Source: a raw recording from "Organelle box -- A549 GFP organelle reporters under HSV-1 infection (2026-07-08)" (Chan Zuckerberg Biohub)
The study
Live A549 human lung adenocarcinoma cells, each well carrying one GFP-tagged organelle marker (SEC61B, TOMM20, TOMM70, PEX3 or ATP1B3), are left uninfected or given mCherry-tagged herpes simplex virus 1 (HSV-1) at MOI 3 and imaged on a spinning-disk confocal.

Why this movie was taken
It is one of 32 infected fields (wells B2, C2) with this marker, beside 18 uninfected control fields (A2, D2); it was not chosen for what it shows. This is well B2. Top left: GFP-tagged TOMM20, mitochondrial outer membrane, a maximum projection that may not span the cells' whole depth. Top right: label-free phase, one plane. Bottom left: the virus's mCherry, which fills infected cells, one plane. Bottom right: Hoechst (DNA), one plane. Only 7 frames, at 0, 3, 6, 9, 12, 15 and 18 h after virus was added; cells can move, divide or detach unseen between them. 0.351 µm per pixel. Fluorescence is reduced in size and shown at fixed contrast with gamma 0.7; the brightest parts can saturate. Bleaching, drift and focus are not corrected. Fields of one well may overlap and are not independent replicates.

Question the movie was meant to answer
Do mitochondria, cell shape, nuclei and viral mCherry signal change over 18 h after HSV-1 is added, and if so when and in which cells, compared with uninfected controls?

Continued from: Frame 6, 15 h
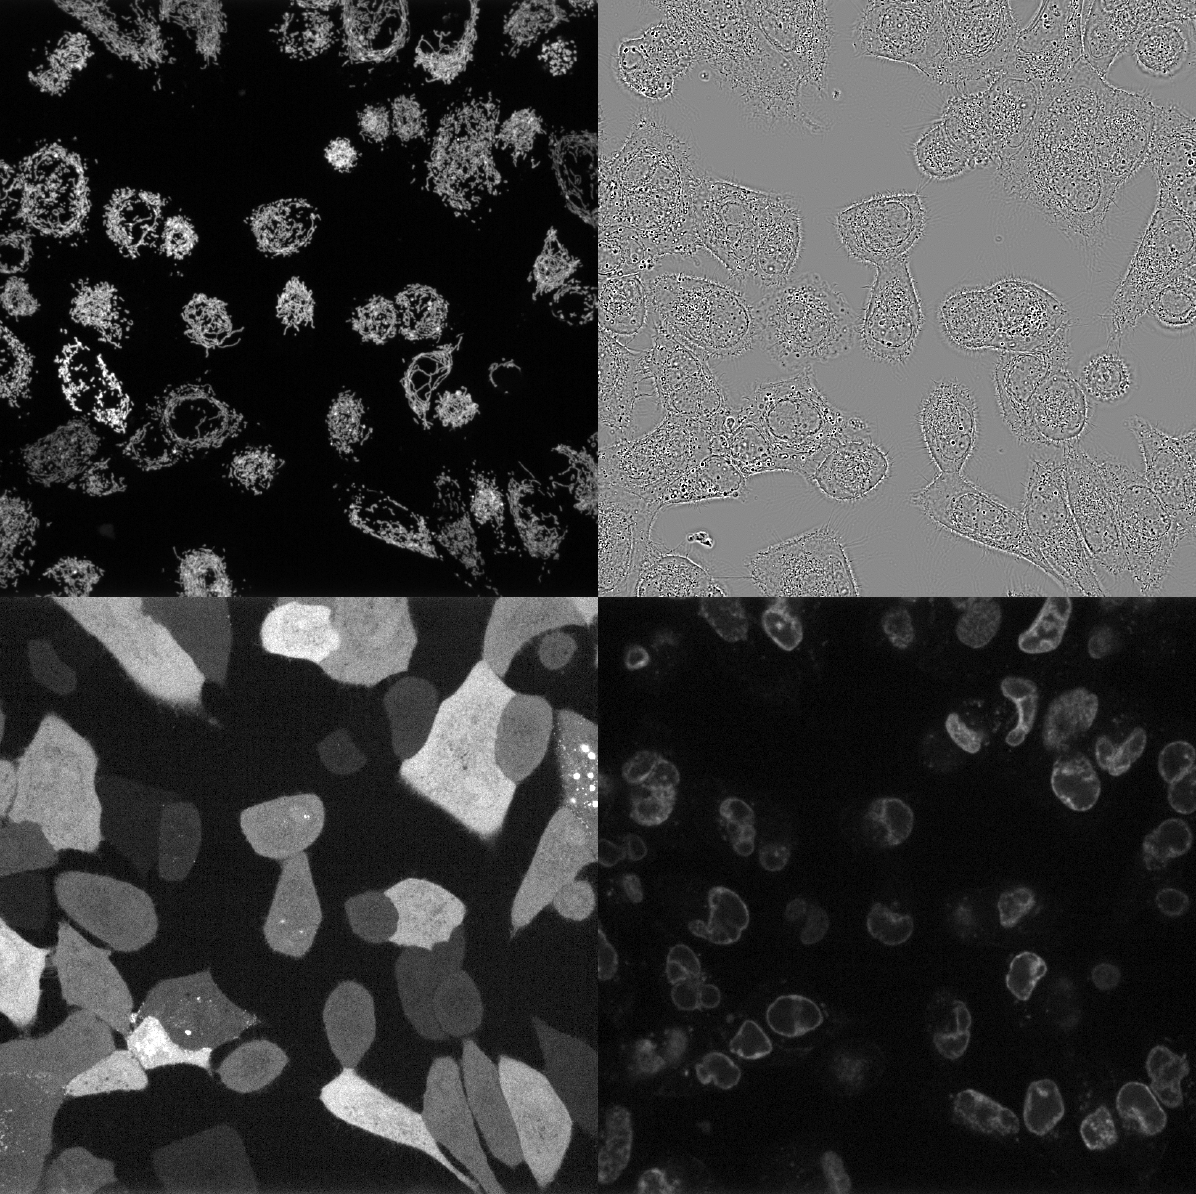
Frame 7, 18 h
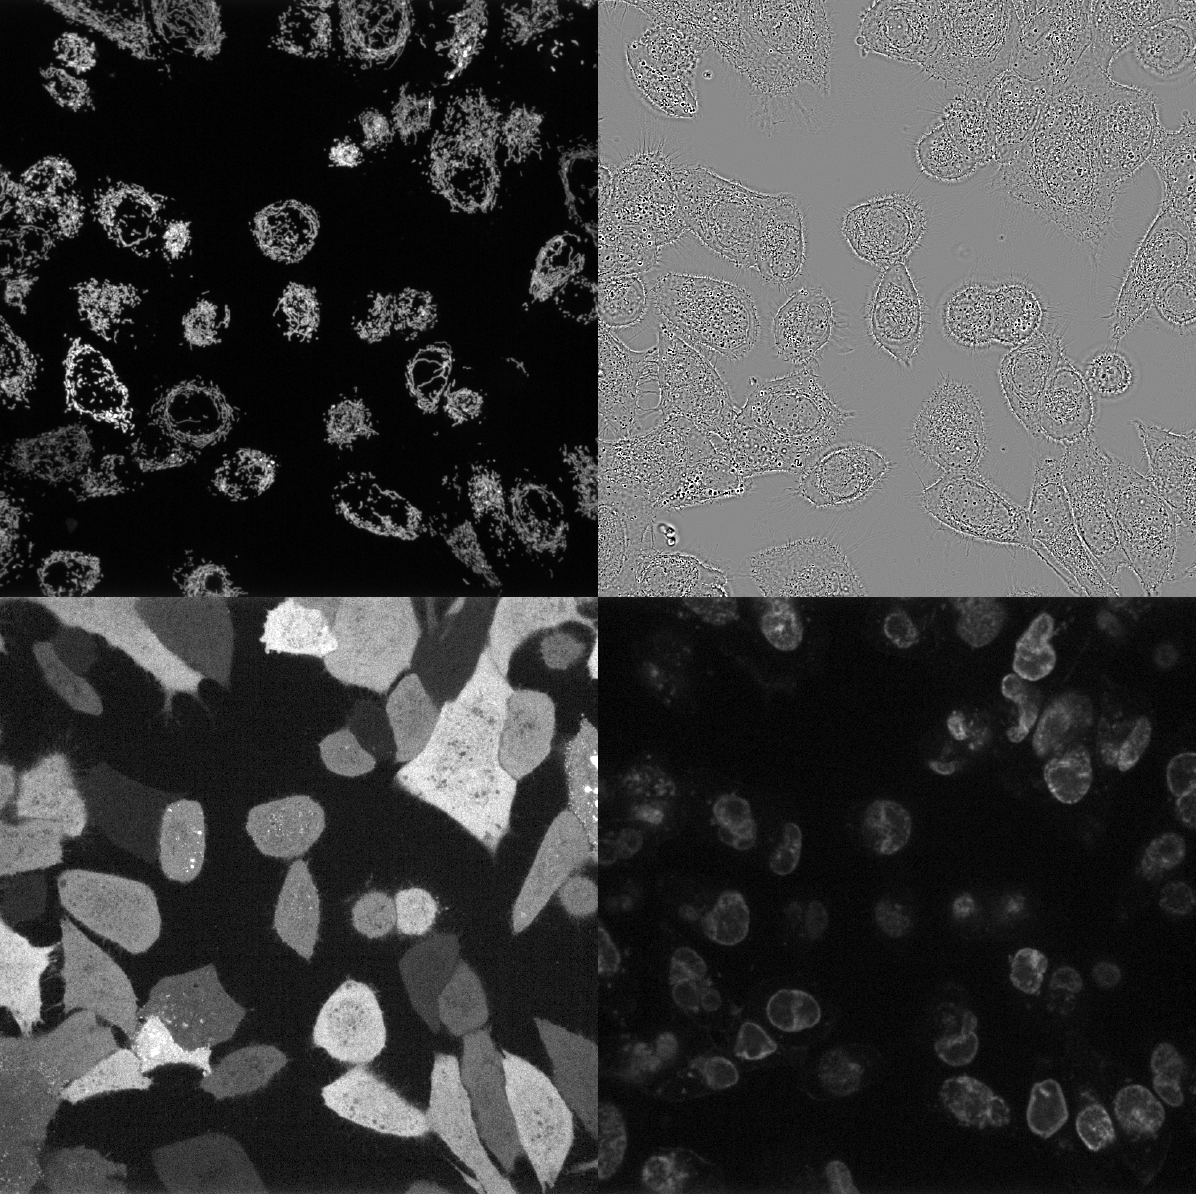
Viral gene expression keeps intensifying while some cells contract further. The oval lower-centre cell climbs from moderate to very bright mCherry, and several late starters brighten; of the late pair, one brightens strongly and the other stays faint. The right-centre positive pair pulls in to two small round cells, and fine retraction fibres fringe many margins. Gaps stay near 35% of the field, against under 10% in uninfected sheets, so these are local changes in a sheet that has stopped recovering.

A reporter-negative cell left of the central pair, the granular one, also shrinks from spread to a fibre-fringed oval, and its TOMM20 network compacts. Its dim, bilobed nucleus shows no clear DNA rim, so contraction alone does not mark reporter expression; the cell may be early in infection, restricted or responding to neighbours. The isolated round cell also stays negative.

Short, granular mitochondria are now common throughout the field. The large, spread positive cell gathers many of its mitochondria into a perinuclear ring. Dark mCherry-excluding spots in it and the lower-centre cell are probably vacuoles or lipid droplets. Puncta multiply in some cells. Dim, blurred nuclei in the rounded pair probably left the focal plane. No mitotic chromatin is visible, although rounding could hide it. Widespread lysis is not evident by 18 h.

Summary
HSV-1 delivers its DNA to the nucleus, where viral genes are transcribed, and the mCherry reporter then accumulates through the cell. Here the A549 sheet was nearly confluent and reporter-negative at 0–3 h, and at least one cell was probably finishing division. By 6 h at least four cells expressed faint mCherry, while many reporter-negative cells had contracted. Gaps grew from about 14% of the field at 3 h to 27% at 6 h and 36% at 9 h, then stayed near 35% although single cells re-spread or contracted. About a dozen cells were clearly positive at 9 h, most at 12 h and nearly all by 15–18 h.

From 9 h, and clearly by 15 h, host DNA formed rims and strands around dim nuclear interiors, probably displaced by replication compartments. TOMM20 networks lengthened into threads at 3–9 h and gathered around nuclei as cells contracted, then broke into shorter, more granular pieces from 12 h, although some positive cells kept long threads. Widespread lysis was not evident.

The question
Largely answered: all four features change, and three uninfected fields examined do not show the same changes. Their sheets close gaps, continue dividing, keep evenly textured nuclei and stay mCherry-negative, and their mitochondria show no comparable lengthening and shortening. Two more infected fields, one from another well, repeat the sequence. Viral mCherry is absent at 0–3 h, first seen in a few cells at 6 h here, and widespread by 15 h. Contraction comes earlier, at 6 h, mostly in cells without reporter. Chromatin remodelling follows, mainly in positive cells (9–18 h); Hoechst also fades in controls, so dimming alone is not viral. Mitochondrial shortening is stronger in reporter-positive than negative areas at 12 h in all three infected fields, but by 18 h that difference is unclear. Other HSV-1 work describes elongation at 8–12 h (PMC11045090) and fragmentation late, consistent with this order. One reporter-negative cell contracts at 18 h with no clear nuclear rim, so contraction does not mark reporter expression. Association with infection is therefore supported; whether viral genes, entry or the inoculum itself causes contraction is not.

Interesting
1. Cells contract by 6 h, before reporter, and some re-spread while mCherry rises. Because uninfected cells keep spreading, general imaging stress is unlikely; entry, an innate response or something in the inoculum could act. The sequence is clear; the cause is not. Compare mock inoculum, UV-inactivated virus and a myosin inhibitor, imaging every 10 minutes.

2. Touching cells differ in infection progress. Of the late pair beside the left gap, one brightens strongly by 18 h while the other stays faint, and two cells remain negative. Genome dose, cell state or restriction could explain this; I am confident of the difference, not its cause. Label incoming genomes, stain ICP4 and follow cells by lineage.

3. Mitochondria first lengthen, before most cells show reporter, and shorten once it accumulates. Fusion followed by fission would fit, but cell rounding and focus also alter apparent length. Both phases repeat in other infected fields; the mechanism is a guess. Image full volumes and compare cells with fission blocked.

4. Some positive cells accumulate bright mCherry puncta, notably at the right edge (15–18 h), and others gain dark mCherry-excluding spots. Puncta could be lysosomal reporter, aggregates or assembly sites; dark spots, vacuoles or lipid droplets. Both are visible, but their identities are guesses. Co-stain LAMP1, viral capsid, Golgi and neutral lipid.

